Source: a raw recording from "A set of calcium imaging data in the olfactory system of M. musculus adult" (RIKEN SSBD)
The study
Two-photon GCaMP imaging in living adult mice of olfactory sensory neurons (OSNs) and mitral/tufted cell dendrites under controlled nasal airflow and odor. Across trials, airflow rate, odor, dilution and periodic versus continuous flow vary.

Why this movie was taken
It is one trial of many in a series on mechanosensory (airflow) responses. It films OSN cell bodies in the olfactory epithelium (site inferred from the folder name 'OE_odor'); GCaMP variant not recorded. Artificial sniffing is inferred at one cycle per 0.6 s. An unnamed odor is probably given; onset near 49 s is inferred from other sampled trials, not recorded. Both panels show the same 509 x 24 µm strip (0.66 µm per displayed pixel). Top: gray fluorescence, brighter with more calcium. Bottom: dF/F against the 42-47 s mean; black no change, red +18%, yellow +48%, white +90% or more (clipped), blue -15%, cyan -30%. The 282 frames, 0.106 s apart, each average 3 scans and cover 30.0-59.8 s of a 60 s recording. Blurring limits detail; detector offset, motion and bleaching are uncorrected, and airflow may move tissue. The trial was not selected for its content and may be uneventful.

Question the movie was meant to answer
Does OSN fluorescence change with the airflow cycle or around the presumed odor time, and if so where, when and in which direction?

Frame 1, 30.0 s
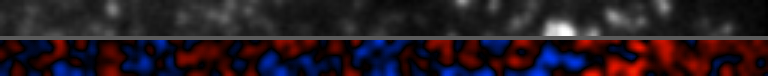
The olfactory epithelium holds densely packed olfactory sensory neurons, each of which sends a dendrite with odor-sensing cilia into the nasal mucus and an axon to the olfactory bulb. Odorant binding to the receptor raises cAMP, which opens CNG channels. Calcium enters, and a calcium-activated chloride current helps depolarize the cell. Spiking opens voltage-gated channels, so GCaMP in the soma reports a mixture of transduction and firing. In other work, some of these neurons also respond to airflow itself, apparently through the same cAMP pathway and depending on the receptor they express (PMC7198493). This trial asks whether airflow pulses, presumably every 0.6 s, drive these somata, and whether a probable odor near 49 s adds to that drive.

At 30.0 s no soma stands out as responding. One structure is much brighter than the rest, but it is about 19 µm wide with two peaks and is cut off by the edge of the strip, so it is probably a cluster of at least two touching somata. Moderately bright neighbors and many dim cells surround it; the differences could reflect resting calcium, GCaMP level or focus. Relative to the later 42–47 s reference, small increases and decreases sit side by side over most of the epithelium, as noise would produce. The moderately bright cells beyond the cluster are more evenly raised, which could be calcium or a slight tissue shift. A single frame cannot reveal airflow locking.

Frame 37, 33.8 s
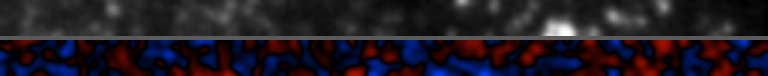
The sensory neurons' fluorescence rises and falls with the airflow cycle, once every 0.60 s, while no cell or group shows a sustained calcium rise. The swing is clearest in the moderately bright cells beyond the brightest cluster, about 11–14% from trough to peak. The cluster itself swings by about 6% and the strip as a whole by about 4%. Most structures peak together, and the dim tissue between somata joins in. The broad excess at 30.0 s and the slight dimming near 32.5 s are therefore mostly different moments of one fast rhythm, rather than a decline or an inhibition.

Two causes could give this rhythm. Pulsed air may move the epithelium slightly through the focal plane, or it may stimulate the neurons mechanically once per pulse. In other work, sensory neurons imaged in awake mice do follow single respiration cycles (PMC9354957). Tissue movement is probably the larger part here, because somata and the gaps between them brighten in step, but calcium cannot be excluded. Averaged over whole cycles, the strip stays within about 1% of the later reference, so resting calcium is steady. The same cells keep their relative brightness, and a shallow dip over the brightest cluster slowly fades.

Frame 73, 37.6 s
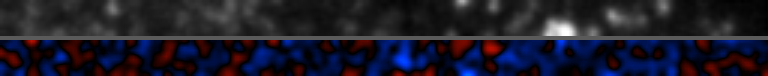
The sensory neurons remain unactivated, and the epithelium keeps the same airflow-locked rhythm. The moderately bright cells swing by about 11–14% and the strip by about 4%, with peaks at the same point of each 0.60 s cycle as before. The shallow deficit at 37.6 s belongs to the low part of that cycle, when somata and the dim tissue between them are dark together. It is not a lasting fall in calcium. Averaged over cycles, the strip stays within 1% of the later reference and the brightest cluster about 2% below it, while one moderately bright cell remains roughly 2–4% above.

The cells hardly shift sideways: the rhythmic displacement along the strip is under 0.1 µm. If movement makes this rhythm, it is probably mostly in depth, carrying cells slightly into and out of focus. The swing is strongest around the moderately bright cells and toward their end of the strip, and weak at the opposite end. That could reflect uneven movement or focus, or airflow-sensitive neurons concentrated on one side. The absence of any slow build-up or decline suggests that repeated air pulses are not progressively recruiting or adapting these cells.

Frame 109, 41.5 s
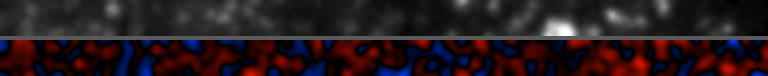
The sensory neurons stay near rest while the airflow-locked rhythm continues unchanged, again about 10–14% from trough to peak in the moderately bright cells and 3–4% across the strip. The faint deficit near 38.3 s and the excess at 40.2–41.5 s are low and high points of separate cycles, which repeat every 0.60 s between those times. Over whole cycles the strip changes by less than 1%, and one moderately bright cell drifts down from about 4% to 1–2% above the later reference. No cell fires distinctly, and this precedes the presumed odor.

Within each cycle the moderately bright cells brighten in about 0.1 s, dim more slowly over the next 0.2–0.3 s, then stay low for about 0.15 s. A pressure pulse pushing the epithelium could make this shape. A brief calcium rise could too: in other neurons, a fast GCaMP6f mouse line loses half its signal in about 0.14 s (PMC4177405), although the variant here is unknown. The shape alone cannot separate the two. The shared timing of somata and dim tissue still favors movement, while light from out-of-focus dendrites and axons would let a real common calcium signal look similar.

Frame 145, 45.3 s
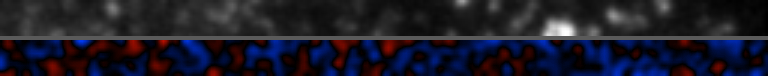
The sensory neurons show only the airflow-locked rhythm, with no soma firing distinctly. The moderately bright cells swing by about 10–17% in each 0.60 s cycle, the brightest cluster by about 8%, and the strip by nearly 4%. The excess at 42.7 s and the deficits at 43.4 and 45.3 s are opposite parts of different cycles; averaged over cycles, the strip is flat to within about half a percent. There is thus no slow loss of calcium and no shared inhibition here.

Most of this interval lies inside the 42–47 s reference, so its average is close to zero by construction, but the fast rise and fall within each cycle is real. Its depth and timing match those of the preceding 12 s. If the neurons themselves respond to each air pulse, they do so without visible adaptation over more than 20 cycles; a mechanical shift of the tissue would be expected to repeat this faithfully. Fluorescence is therefore locked to the airflow period, but whether calcium follows it remains uncertain. An odor response must exceed this rhythm in single frames, or stand clear of the nearly flat average over cycles.

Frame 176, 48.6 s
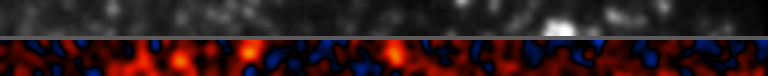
A few sensory neurons now show the movie's first clearly cell-sized calcium rise. Until about 48.3 s the epithelium only repeats its airflow-locked rhythm. Three soma-sized spots then begin to rise together at 48.4–48.5 s, within about one frame of each other. By 48.6 s they are roughly 30–45% above reference, with a weaker, broader rise beside one of them. That is several times the rhythm's usual swing in these cells. All lie among dim cells away from the brightest cluster, which shows little beyond its usual cycle, as do its moderately bright neighbors.

This sparse pattern, unlike the shared rhythm, fits selective activation. Each mature neuron typically expresses one receptor type, so a stimulus should recruit only scattered cells. Odorant arrival probably raises cAMP in them, opening CNG channels and triggering spikes that load the somata with calcium. The broader rise could be out-of-focus cells or dendrites.

The rise begins slightly before the inferred odor time of 49 s, which is approximate. An odor reaching the mucus at about 48.3–48.5 s would fit, but neither valve nor odor was recorded, and a change in flow rate could also recruit selected neurons. Local tissue movement is unlikely because most cells keep their place and usual brightness cycle. Whether the rise persists is still unknown.

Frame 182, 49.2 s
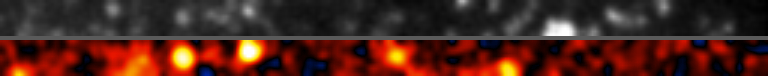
The sensory neurons' selective response persists and recruits more cells, which makes noise or passing tissue movement an unlikely cause. The two strongest somata climb from about 40% above reference at 48.7 s to roughly 80–90% at 49.2 s, brightening in raw fluorescence too. The third rises more slowly and unevenly to near 50%. A new cell, on the side toward the brightest cluster, appears at about 48.7 s and reaches 40–50% by 48.9–49.2 s. A spot near the opposite end of the strip follows at about 48.9 s, and the broader patch beside the leading pair also strengthens.

Staggered onsets and unequal slopes probably reflect differing receptor affinity, odorant arrival or GCaMP level. Continued climbing suggests that calcium enters faster than it is cleared, with indicator lag smoothing individual spikes. The climb is stepped rather than smooth. One leading soma slips back and the other slows at 48.8–48.9 s, as unresponsive cells dim in the low part of the airflow cycle, and both jump at 49.2 s as those cells brighten. Movement through focus could impose these steps on a steady rise, but odor delivered in separate air pulses could do the same. The strip-wide brightening at 49.2 s includes that recurring peak. The airflow rhythm keeps its period through this onset, so no change in sniffing rate accompanies the response, though flow strength is not measured.

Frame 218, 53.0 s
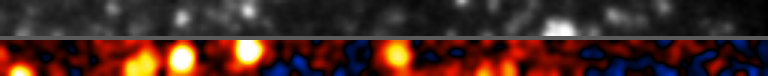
The sensory neurons hold a sparse, sustained calcium response while their time courses diverge. Both leading somata pass the 90% display limit by 49.8 s. Their raw brightness climbs until about 51.5–52 s, and by 53.0 s one is still near its maximum while the other has begun to ease. The third soma peaks close to 90% at about 51–52 s and is already falling by 53.0 s. The spot near the far end reaches about 80% and holds. The broader patch peaks near 65% and settles toward 55%. The late recruit near the brightest cluster fades from about 50% to 35%, while a weaker spot beside it reaches about 33% and stays.

Plateaus suggest that continued stimulation balances calcium entry against extrusion. The fading cell probably adapts, perhaps through calcium–calmodulin reducing CNG-channel sensitivity, although weaker receptor drive could also explain it. Tissue around the responders also gains roughly 4–10%, and a few moderately bright cells gain 10–17%, while those beyond the brightest cluster stay near zero on average. This faint excess may be weaker recruitment or light from out-of-focus responders.

The airflow rhythm continues in responders and non-responders alike. The leading somata are now about three times brighter than before, and their swing grows almost in proportion, staying near 13–19% of their own brightness and in step with unresponsive cells. That scaling is what movement through focus should produce, though odor entering with each air pulse could contribute.

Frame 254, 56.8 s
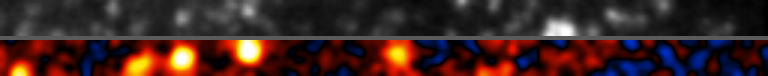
The responding sensory neurons enter a slow, incomplete decline, with calcium still well above its pre-response level at 56.8 s. Both leading somata dim in raw fluorescence and their clipped cores shrink; averaged over airflow cycles, their rise falls to about 70–75% of its peak even though they still reach the 90% limit. The third soma falls steadily across the interval, from about 77% to 55% above reference, and the broad patch from 57% to about 40%. The far-end cell holds better, near 65–70%. The late recruit near the brightest cluster drops to about 25%, while the weaker spot beside it barely changes.

Because the fall is gradual and lacks a shared sharp step, calcium extrusion probably now slightly exceeds entry as cAMP signaling adapts. Odor ending or thinning in the mucus could look similar, with slow calcium clearance and GCaMP decay hiding the offset. The moderately bright cells beyond the brightest cluster dip at 54.3 s and again in every 0.60 s airflow cycle, with an average close to zero, so these dips are not inhibition. The leading somata also still rise and fall with each cycle, by about 15% of their own brightness and nearly in step with those unresponsive cells. The rhythm has not weakened along with the odor-time response, which again suggests that much of it is movement.

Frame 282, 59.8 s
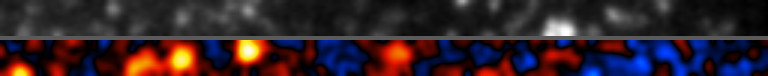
The responding sensory neurons keep losing calcium, unevenly, and none of the strong responders is back to baseline as the movie ends, about 11 s after activation began. Averaged over the last airflow cycles, the leading pair and the third soma keep about half to 60% of their peak rise, the broad patch about half and the far-end cell about two thirds. The late recruit near the brightest cluster keeps only about a third. This spread probably reflects different receptor drive, adaptation and calcium extrusion among cells.

The dimming at 59.3 s is one low point of the airflow cycle, not an odor offset: the leading somata and the moderately bright unresponsive cells dim together, rebound at about 59.4 s, and dim again by 59.8 s. The deficit at 57.4 s and its reversal by 57.8 s belong to the same rhythm. One leading soma drops below the 90% limit at these low points. The third soma's fall to about 30% at 59.8 s is confined to the last frame, so it cannot be called a lasting change.

Overall, the trial supports sparse, sustained activation near the presumed odor time, on top of a fluorescence rhythm locked to the airflow period throughout. The stimulus's identity, and how much of the rhythm is calcium rather than tissue movement, remain unresolved.

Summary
Olfactory sensory neurons carry odor-binding cilia in the nasal mucus. In other work, receptor activation raises cAMP and opens CNG channels; calcium entry and spiking then brighten GCaMP in the soma. From 30.0 to about 48.3 s, no neuron here showed a sustained response, but fluorescence rose and fell every 0.60 s, with the airflow period, through somata and the dim tissue between them. This rhythm is probably mostly tissue moving through focus, and it continued to the end. At 48.4–48.5 s, three cells among dim neighbors began to rise, reaching roughly 30–45% by 48.6 s. More sites joined within half a second, and the two leading somata passed the 90% display limit by 49.8 s. Most responses peaked near 51–53 s, although one late recruit had already weakened. A slow, uneven decline followed, with the strong responders still raised at 59.8 s. The plateau probably reflects calcium entry balancing extrusion, and the decline adaptation, stimulus loss or both. The brightest cluster and most other cells showed at most a weak rise.

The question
The movie answers both parts for fluorescence, but only partly for calcium. Fluorescence does change with the airflow cycle: it swings by about 3–4% across the strip and 10–17% in the moderately bright cells beyond the brightest cluster, with a steady period and almost the same timing before and after the response. Some responders, including the third soma and the broad patch, show little of it. Shared timing of somata and gaps favors movement through focus. So does the leading somata's swing, which grew nearly in proportion to their brightness. Mechanosensory calcium, or odor entering with each pulse, cannot be excluded.

Around the presumed odor time, fluorescence clearly increases in a sparse set of about seven sites: it is absent until 48.3 s, present by 48.5 s, strong at 51–53 s and incompletely recovered at 59.8 s. No lasting cell-specific decrease appears; the deficits are low points of the airflow cycle. Odor is the likely cause, but neither its identity nor its onset was recorded. The airflow period did not change at the onset, which argues against a switch in sniffing rate, although a change in flow strength remains possible.

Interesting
1. The strong responders were fairly dim at rest, while the brightest cluster, probably two or more somata, rose by less than 10%. Its cells might have high resting calcium, more GCaMP or receptors that do not detect this stimulus. Confidence is high for the contrast, low for the cause. Co-expressing a calcium-insensitive reference protein and testing an odor panel would help.

2. The late recruit near the brightest cluster faded by 53.0 s and kept only about a third of its peak rise by 59 s, while the leading somata kept nearly 60%. Weaker receptor drive or faster adaptation could explain this. Confidence is high that the courses differ, low for mechanism. Repeated doses and odor durations, then disrupted calcium–calmodulin feedback on CNG channels, would test it.

3. The leading pair and broad patch lie within about 70 µm. This could reflect local odor access, related receptor expression or chance, and the patch may include out-of-focus cells or dendrites. Confidence in true clustering is low. Volumetric imaging across animals, followed by receptor mapping of responders, would test it.

4. The airflow rhythm is uneven, strongest at the moderately bright end of the strip and in the leading pair. Confidence is high that it is locked to the airflow period, low that it reports calcium. A calcium-insensitive reference protein, continuous airflow, and blocking cAMP signaling would separate movement from mechanosensation.

